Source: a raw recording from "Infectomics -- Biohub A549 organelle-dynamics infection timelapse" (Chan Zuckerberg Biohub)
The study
A collection of live A549 human lung adenocarcinoma cells carrying fluorescent reporters, filmed in 3D over time on a combined label-free and light-sheet microscope (Mantis), uninfected or infected with Zika or Dengue virus. With this marker there are 30 Zika fields (five wells) and 6 uninfected fields (one well).

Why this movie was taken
It is one field of the Zika set, MOI 5, not chosen for what it shows. Left, fluorescence: green is G3BP1, a cytosolic protein that gathers in stress granules; magenta is pAL17, a viral infection reporter. The record does not describe its design; from general knowledge, flavivirus sensors of this kind are anchored in the endoplasmic reticulum and enter the nucleus once cut by the viral protease. Right, label-free phase of the same field, one plane. 55 frames, 30 min apart, from 3 to 30 h after infection (taking the archive's time as that of the first frame); 0.227 µm per pixel. Fluorescence is a projection that may not span the cells' whole depth, at fixed contrast with gamma 0.7; the brightest parts can saturate. Bleaching, drift and focus are uncorrected.

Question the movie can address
Do the distributions of G3BP1 and the infection reporter, and the cells' appearance, change over this period, and if so when and in which cells?

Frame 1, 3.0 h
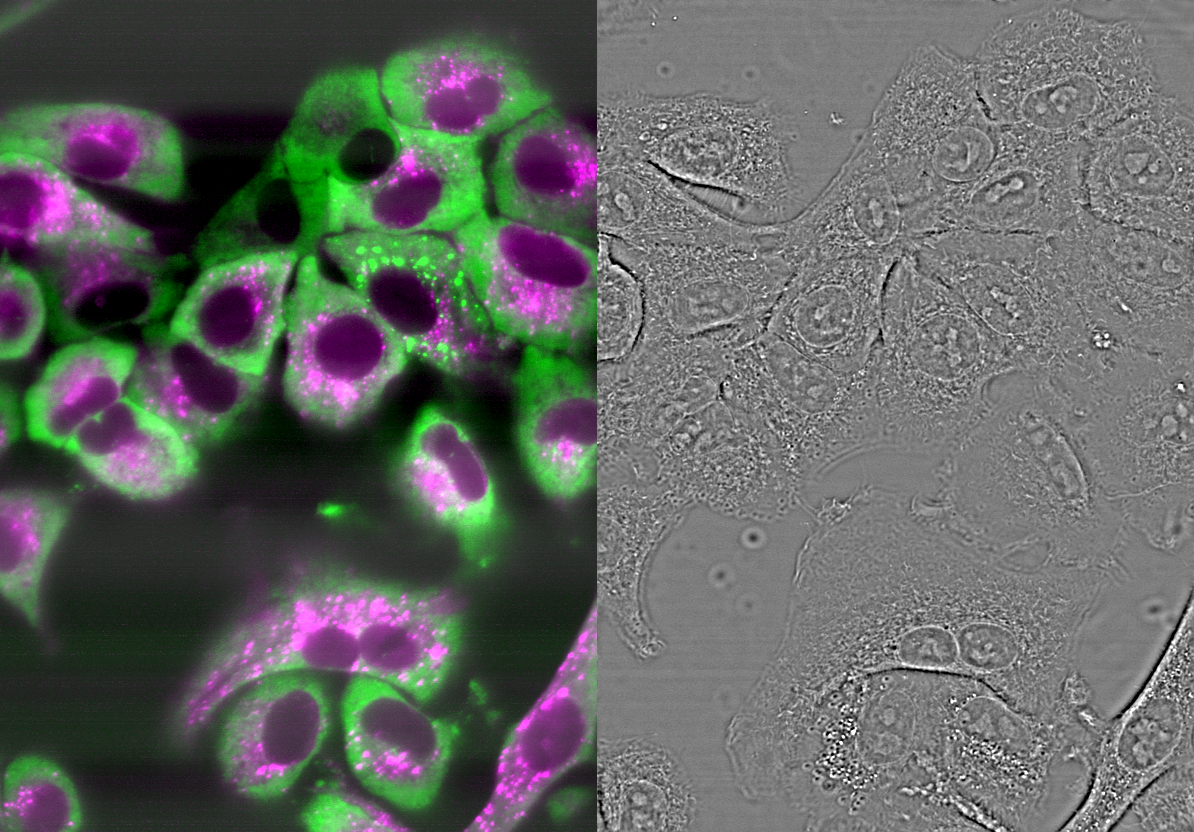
These A549 lung epithelial cells carry two reporters that should respond to different stages of Zika infection. G3BP1 is an RNA-binding protein normally dissolved in the cytosol. When translation initiation stalls, often through eIF2α kinases such as PKR sensing double-stranded RNA, it condenses with untranslated mRNA into stress granules. In other work, flaviviruses often suppress this response, and Zika capsid and other proteins bind G3BP1. pAL17 is probably held at the ER until the viral protease cuts it, so nuclear build-up would report viral polyprotein processing.

At 3 h, most cells look unstressed and not yet detectably infected: G3BP1 is smooth through the cytoplasm and excluded from nuclei, while pAL17 lies in perinuclear patches and puncta, with only a weak nuclear signal that may be baseline. The puncta may be ER-derived or lysosomal accumulations of the reporter. Reporter levels differ widely; two neighbouring cells in the upper cluster show almost no pAL17, so they could be infected without revealing it.

One cell in that cluster already holds many G3BP1 granules around a dark nucleus. Stress this early, without nuclear pAL17, may be unrelated to viral replication. Phase shows spread, attached cells with intact nuclei and nucleoli, including a large binucleate cell.

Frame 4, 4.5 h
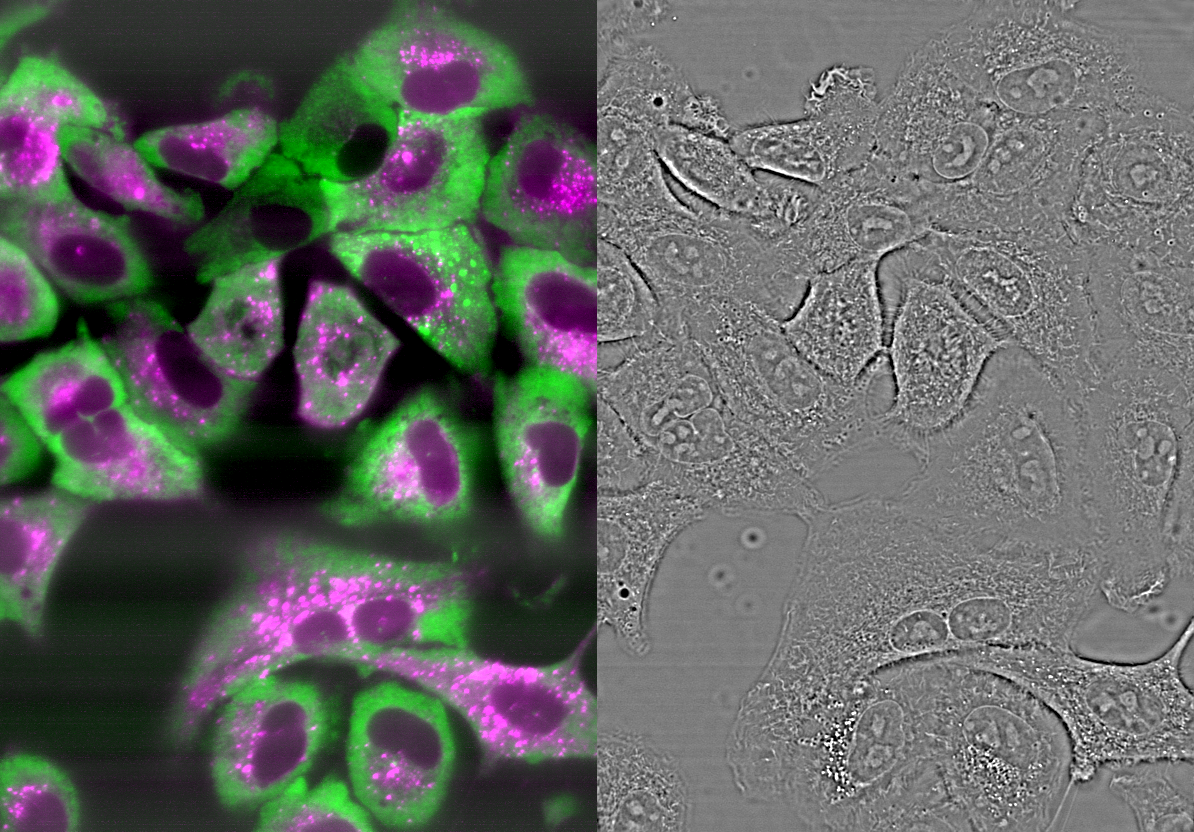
The cells are still cycling and moving, with no sign yet of a shared infection response. A cell at the upper left edge rounds up by 3.5 h with its chromosomes aligned in a metaphase plate. It has split into two daughters by 4.0 h, and these are flattening again by 4.5 h. Two neighbours in the central cluster then enter mitosis together, probably in prometaphase: they retract, lose their nuclear outlines, and G3BP1 flows into the former nuclear space around chromosomes that exclude it. Their similar timing may mean they are sisters. In these cells, envelope breakdown mixes nuclear and cytoplasmic pools, so the changed pAL17 pattern does not report protease cleavage.

The cell with G3BP1 granules is recovering: its granules become fewer and smaller as diffuse G3BP1 returns, and it stays attached. This fits reversible stress with translation resuming, though viral suppression of granules cannot be excluded. Its nuclear pAL17 rises only to about its neighbours' level, and non-dividing cells elsewhere show no clear nuclear build-up.

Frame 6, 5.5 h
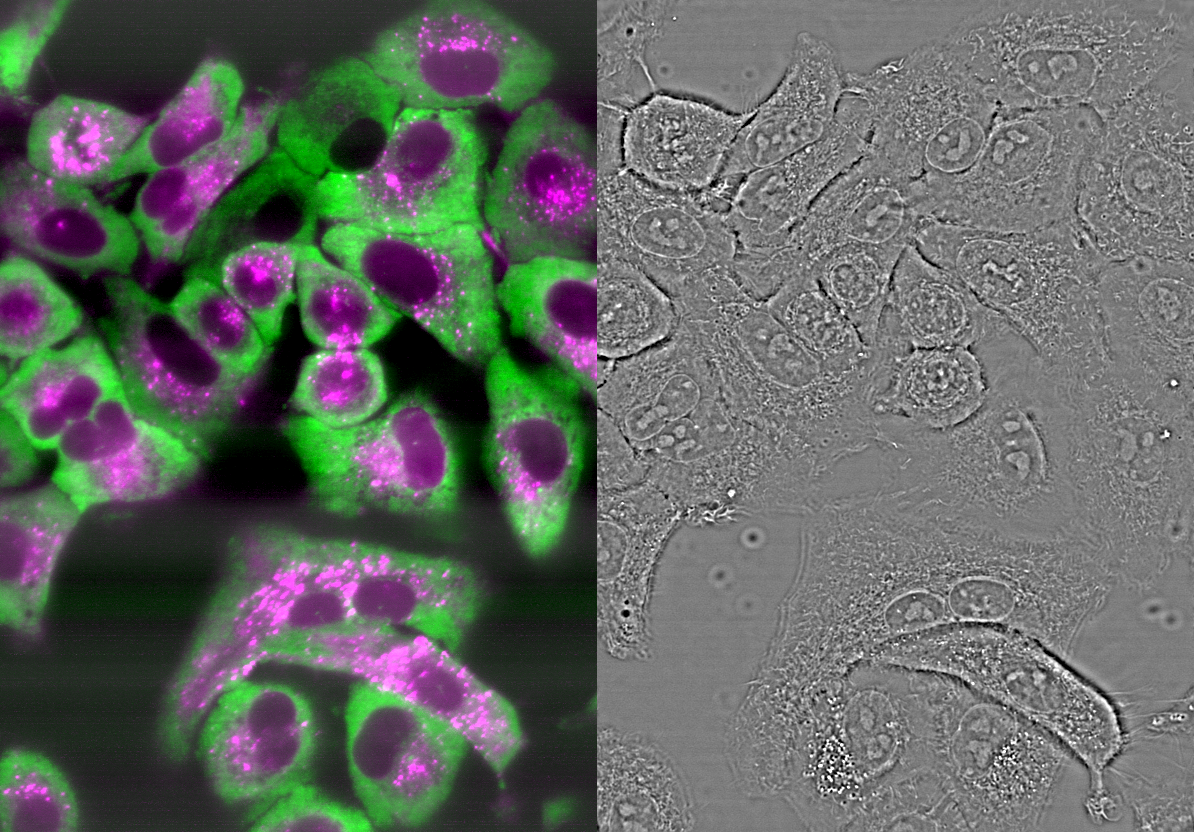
Both central cells complete mitosis, so early exposure to virus has not stopped division here. Each has split into two small, round daughters by 5.0 h. By 5.5 h the daughters are spreading and have rebuilt nuclei that exclude G3BP1, as expected once envelopes close and nuclear transport resumes. One pair still touches at a narrow junction rich in pAL17, probably at or beside the midbody. Bright pAL17 over these new nuclei may be membrane clusters projected above them or reporter trapped during reassembly, so it is weak evidence for protease cleavage.

The formerly granular cell loses nearly all its G3BP1 granules while diffuse G3BP1 returns, completing a recovery that took about 2.5 h. Its pAL17 puncta persist, so the two structures are distinct.

At the upper left, another cell retracts as G3BP1 enters its centre and pAL17 clumps there, probably entering mitosis. The elongated, pAL17-rich cell migrates between its lower neighbours, withdrawing its rear. Non-dividing nuclei show no shared pAL17 rise.

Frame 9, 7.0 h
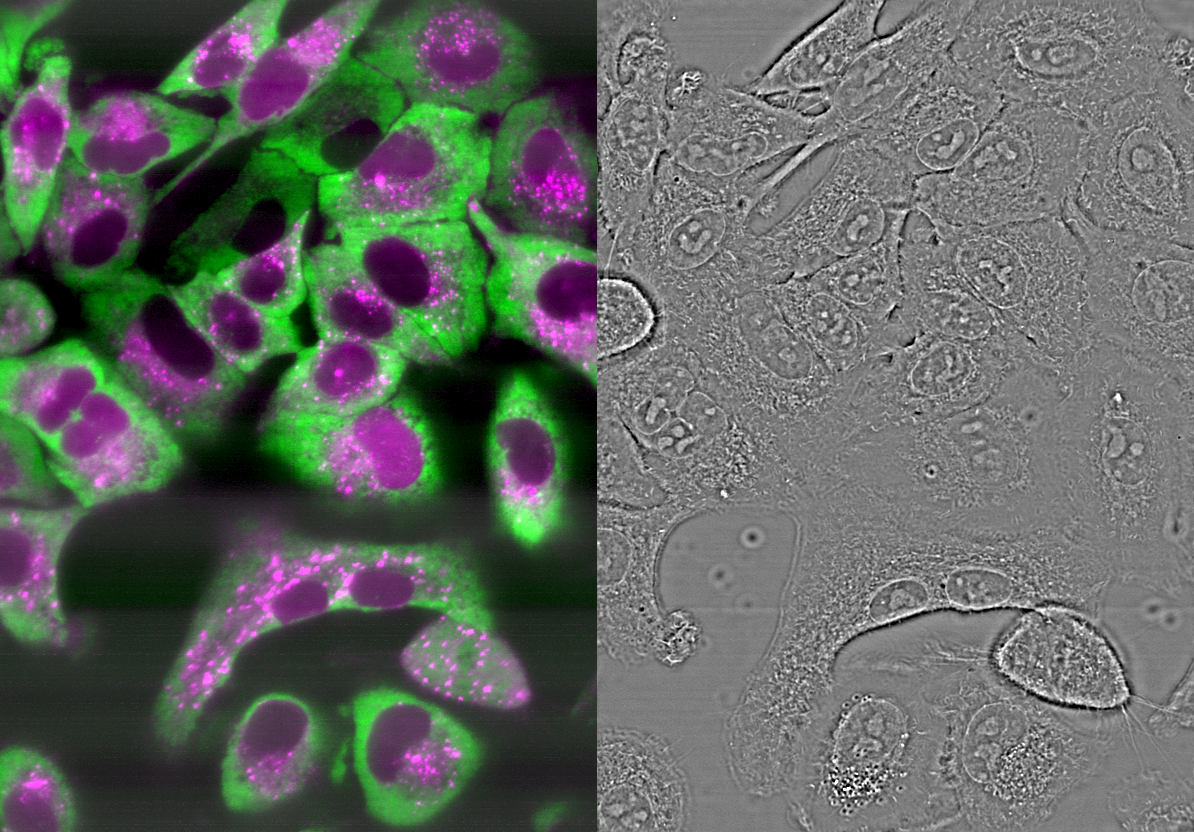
The cells' reporters now start to differ in a way that might reflect infection. Just below the central daughter cells, one non-dividing cell builds up pAL17 evenly through its nucleus, a rise that begins by 6.0 h and is plain by 6.5 h, and the nucleus becomes larger and rounder by 7.0 h. G3BP1 is still excluded and nucleoli persist in phase, so its envelope appears intact. Protease-released reporter entering the nucleus could do this, but so could early prophase or a change in nuclear height. It is a candidate only; its G3BP1 shows no granules.

The four central daughters flatten while pAL17 fades over most of their nuclei, which argues against cleavage there and for leftovers of division. One keeps an isolated spot. The retracting upper-left cell has probably divided too, its daughters spreading apart.

The elongated pAL17-rich cell spreads a broad front, then between 6.5 and 7.0 h contracts into a refractile body trailing retraction fibres, with no nuclear outline visible. A left-edge cell rounds similarly. Both are probably entering mitosis, though stress-driven contraction remains possible.

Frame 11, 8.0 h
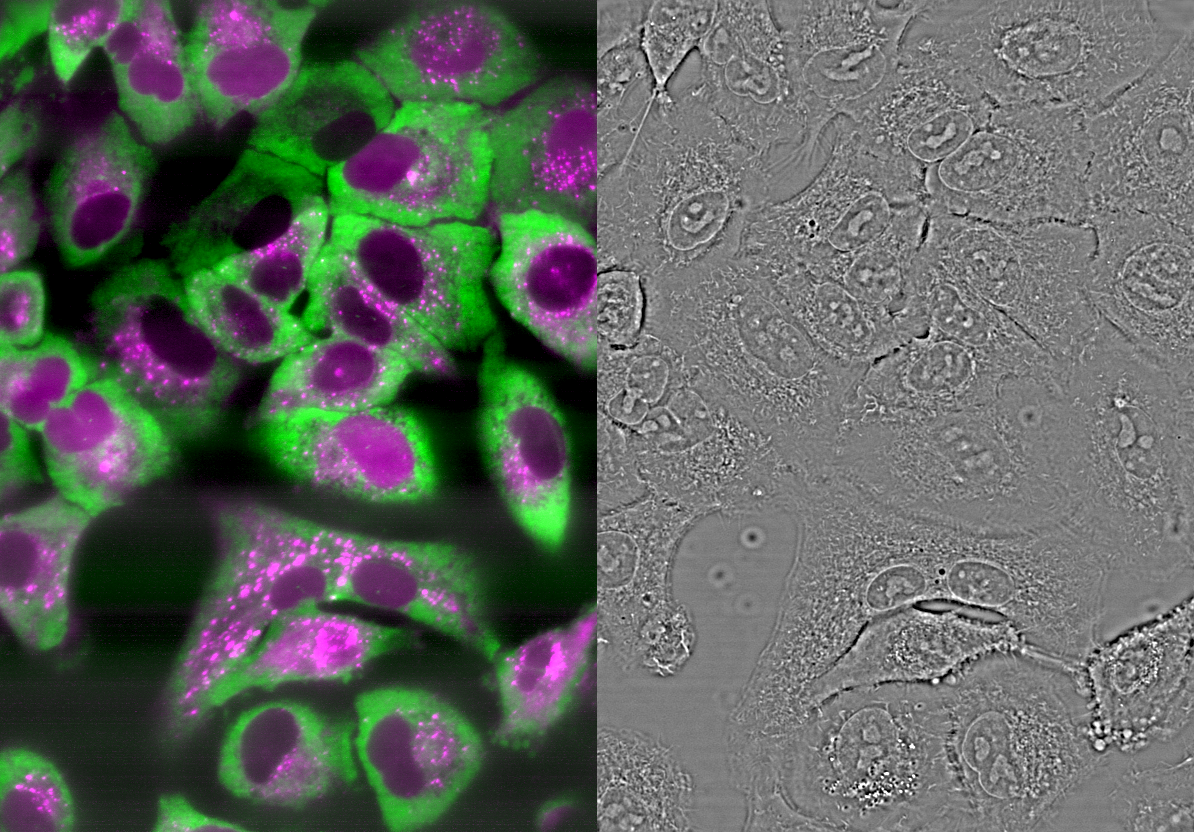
The pAL17-rich cell that had contracted completes division, so its rounding was mitosis rather than stress-driven collapse. By 7.5 h it has become two daughters, and by 8.0 h these have moved apart and are spreading, still joined by a thin strand that is probably an intercellular bridge or a retraction fibre. One flattens against the binucleate cell while the other blebs at its edge, common as daughters respread. Dense pAL17 over their centres again follows envelope breakdown, so it says little about cleavage. The rounded left-edge cell is smaller at 7.5 h and has a G3BP1-excluding centre at 8.0 h; it probably divided too, with its sister outside the field.

The candidate below the central daughters keeps its pAL17-filled nucleus without rounding up. About 2 h after the rise began, early prophase is less likely, and reporter cleavage gains some support. Its nuclear signal has levelled off at nearly twice its starting level. It is no longer alone: nuclear pAL17 is beginning to rise in two touching left-cluster cells and in a cell at the upper right, none of them dividing. The candidate's G3BP1 stays diffuse, with no granules.

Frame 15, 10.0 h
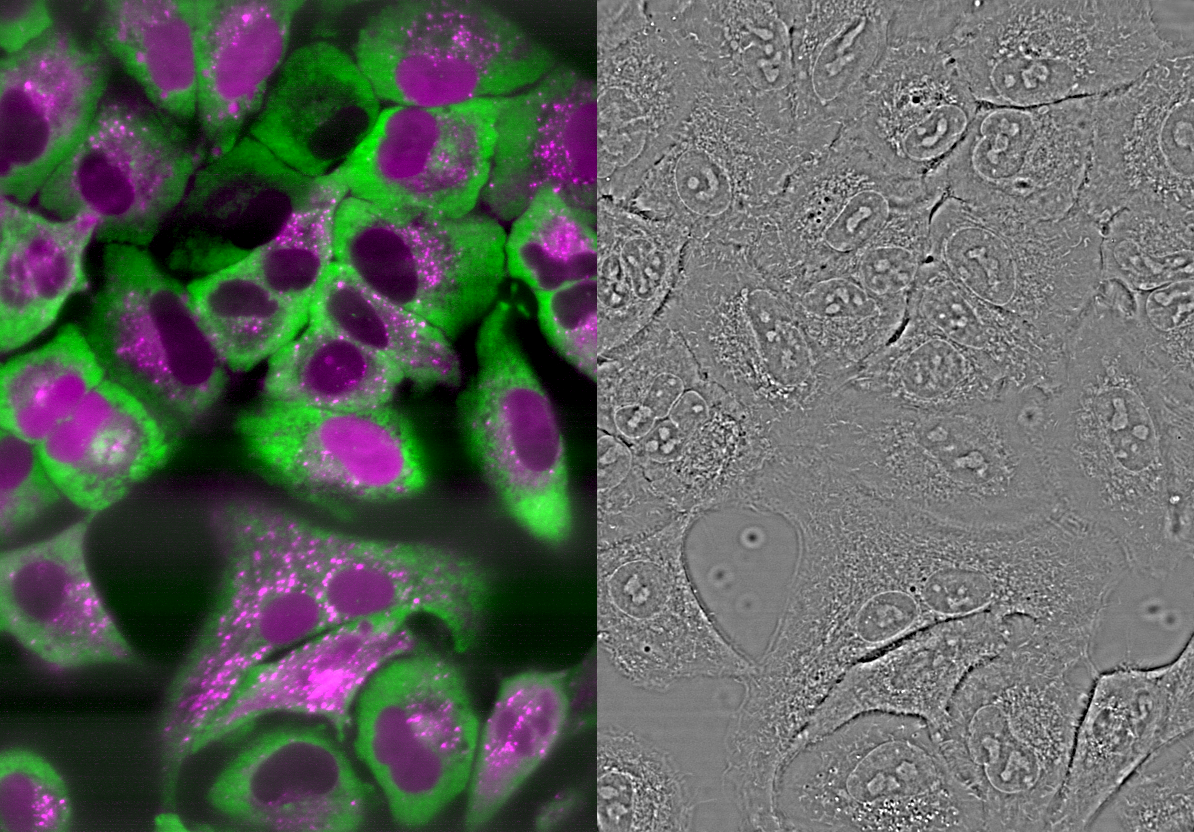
The candidate cell below the central daughters has now kept its nucleus full of pAL17 for about 3.5 h without rounding up, so prophase no longer explains it well. Its signal stays even and G3BP1 remains excluded, as expected if cleaved reporter is being imported through an intact envelope. The two touching left-cluster nuclei are now strongly filled, and two nuclei at the upper right are filling. One left-cluster nucleus lies beside a compact patch, visible from about 9 h, containing both pAL17 and G3BP1. That could be a remodelled ER region, but crowded organelles would look similar. The central daughters' nuclei stay low in pAL17, so the pattern is specific to certain cells. Uninfected fields of this experiment show no such sustained filling of non-dividing nuclei, and in other work a comparable reporter became visible in A549 nuclei by 8 h of Zika infection (PMC5850402), so infection is likely, though not proven cell by cell.

Division continues: the right-edge cell retracts at 8.5 h as G3BP1 enters its centre, and two daughters lie there by 9.0 h, respreading by 10.0 h. The pAL17-rich daughters flatten, with irregular G3BP1-poor nuclear areas reappearing while bright pAL17 clusters persist. No cell forms obvious stress granules, which could mean either little stress signalling or viral suppression.

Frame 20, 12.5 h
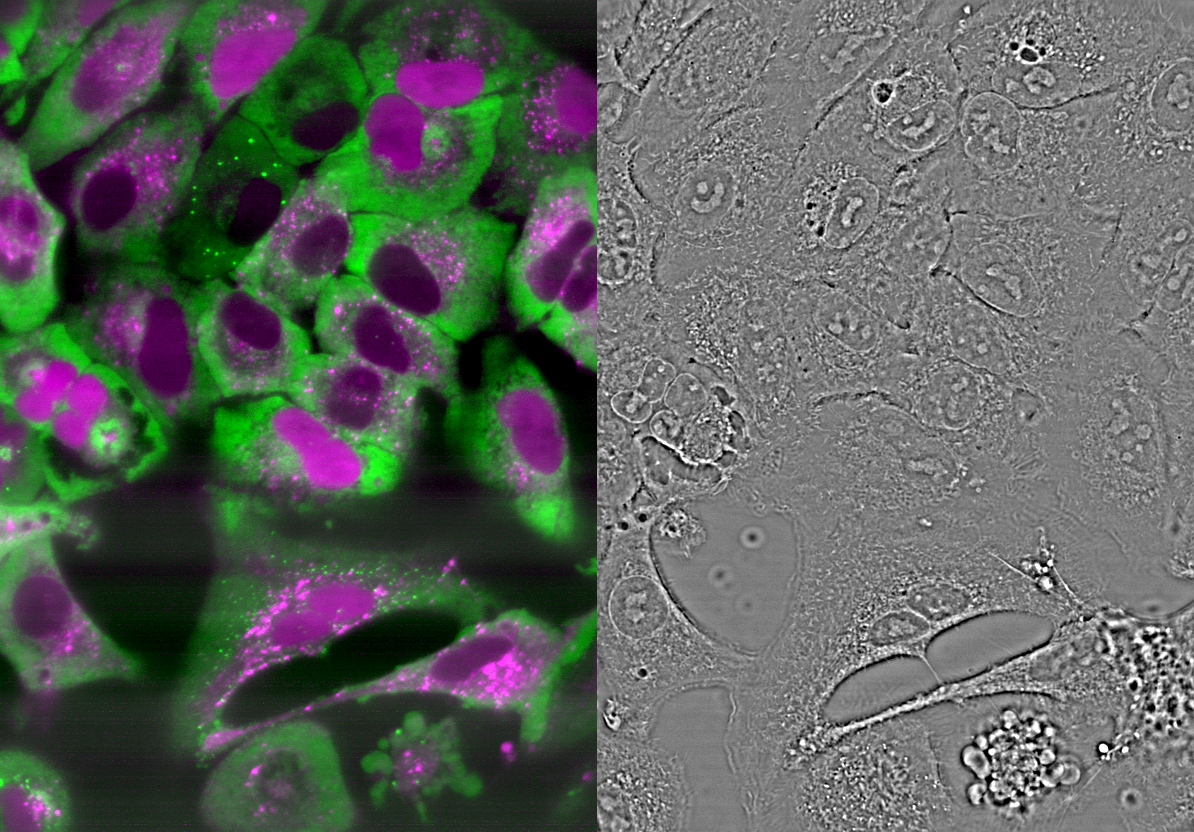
Stress signalling now reaches several cells, though not together, and with different outcomes. The binucleate cell condenses G3BP1 into many granules by 10.5 h, while its nuclear pAL17 rises about 1.5-fold; the granules shrink from 11.5 h as it stays attached, suggesting partial relief of translational arrest. Its lobed-nucleus neighbour forms larger granules at 11.5 h, has fewer by 12.0 h beside a small perinuclear G3BP1 patch, and by 12.5 h has collapsed into blebs, probably apoptosis. The small pAL17-rich cell beside it had blebbed by 11.0 h without visible granules, so granules neither guarantee death nor always precede it. A bottom-left cell gains granules by 12.0 h and a low-pAL17 cell in the upper cluster at 12.5 h. Uninfected fields show no such granular cells, so viral RNA sensing could drive this, but other stresses remain possible, and any viral suppression of granules is incomplete.

The left-cluster patch of G3BP1 and pAL17 becomes ring-shaped while clear spaces open in that cell's cytoplasm from 10.5 h. A similar patch gathers beside a pAL17-filled nucleus at the upper right, which is indented by 12.0 h. In other work Zika replication compartments are mostly ring-shaped, built from ER beside the nucleus (PMC13517270), and G3BP1 is found in replication complexes (PMC6613768), so infection gains support. The candidate's nucleus also bends, still filled with pAL17.

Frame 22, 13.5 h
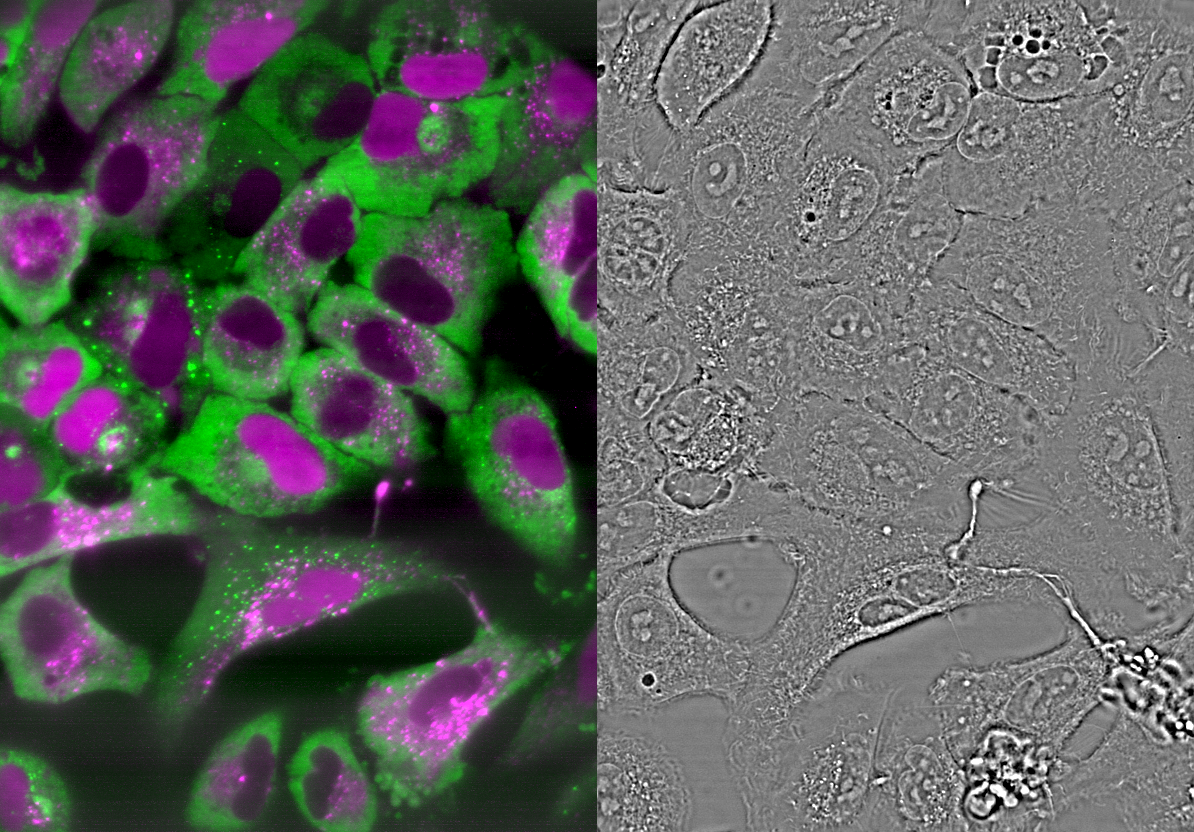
Stress signalling is moving between cells rather than rising across the culture. In the low-pAL17 upper cell, the G3BP1 granules become smaller by 13.0 h but not fewer, so its arrest has eased little. Meanwhile a dim left-cluster cell condenses granules between 13.0 and 13.5 h. Its nuclear pAL17 looks weak only because the cell holds little reporter: the nucleus, once much darker than the surrounding cytoplasm, is now brighter than it, and a small G3BP1 patch forms alongside, so cleavage there is plausible. The binucleate cell's granules become more numerous again, either incomplete recovery or a second round of translational arrest. At the right of the central group, a cell whose nucleus has been filling since about 10 h shows its first small granules at 13.5 h.

Strongly pAL17-filled cells also change in other ways. The neighbour above the upper-right patch-bearing cell develops clear vacuoles by its nucleus that exclude G3BP1; in other work Zika swells ER-derived vacuoles, but other organelles could look alike. The patch in the upper-right cell itself rounds up into a ring. The left-cluster cell keeps its mixed patch, contracts and turns granular in phase, while the candidate bends further around a perinuclear zone, its nucleus still filled.

A bottom cell divides by 13.0 h, so the cell cycle still runs in some cells. The pAL17-rich daughter withdraws its long tail.

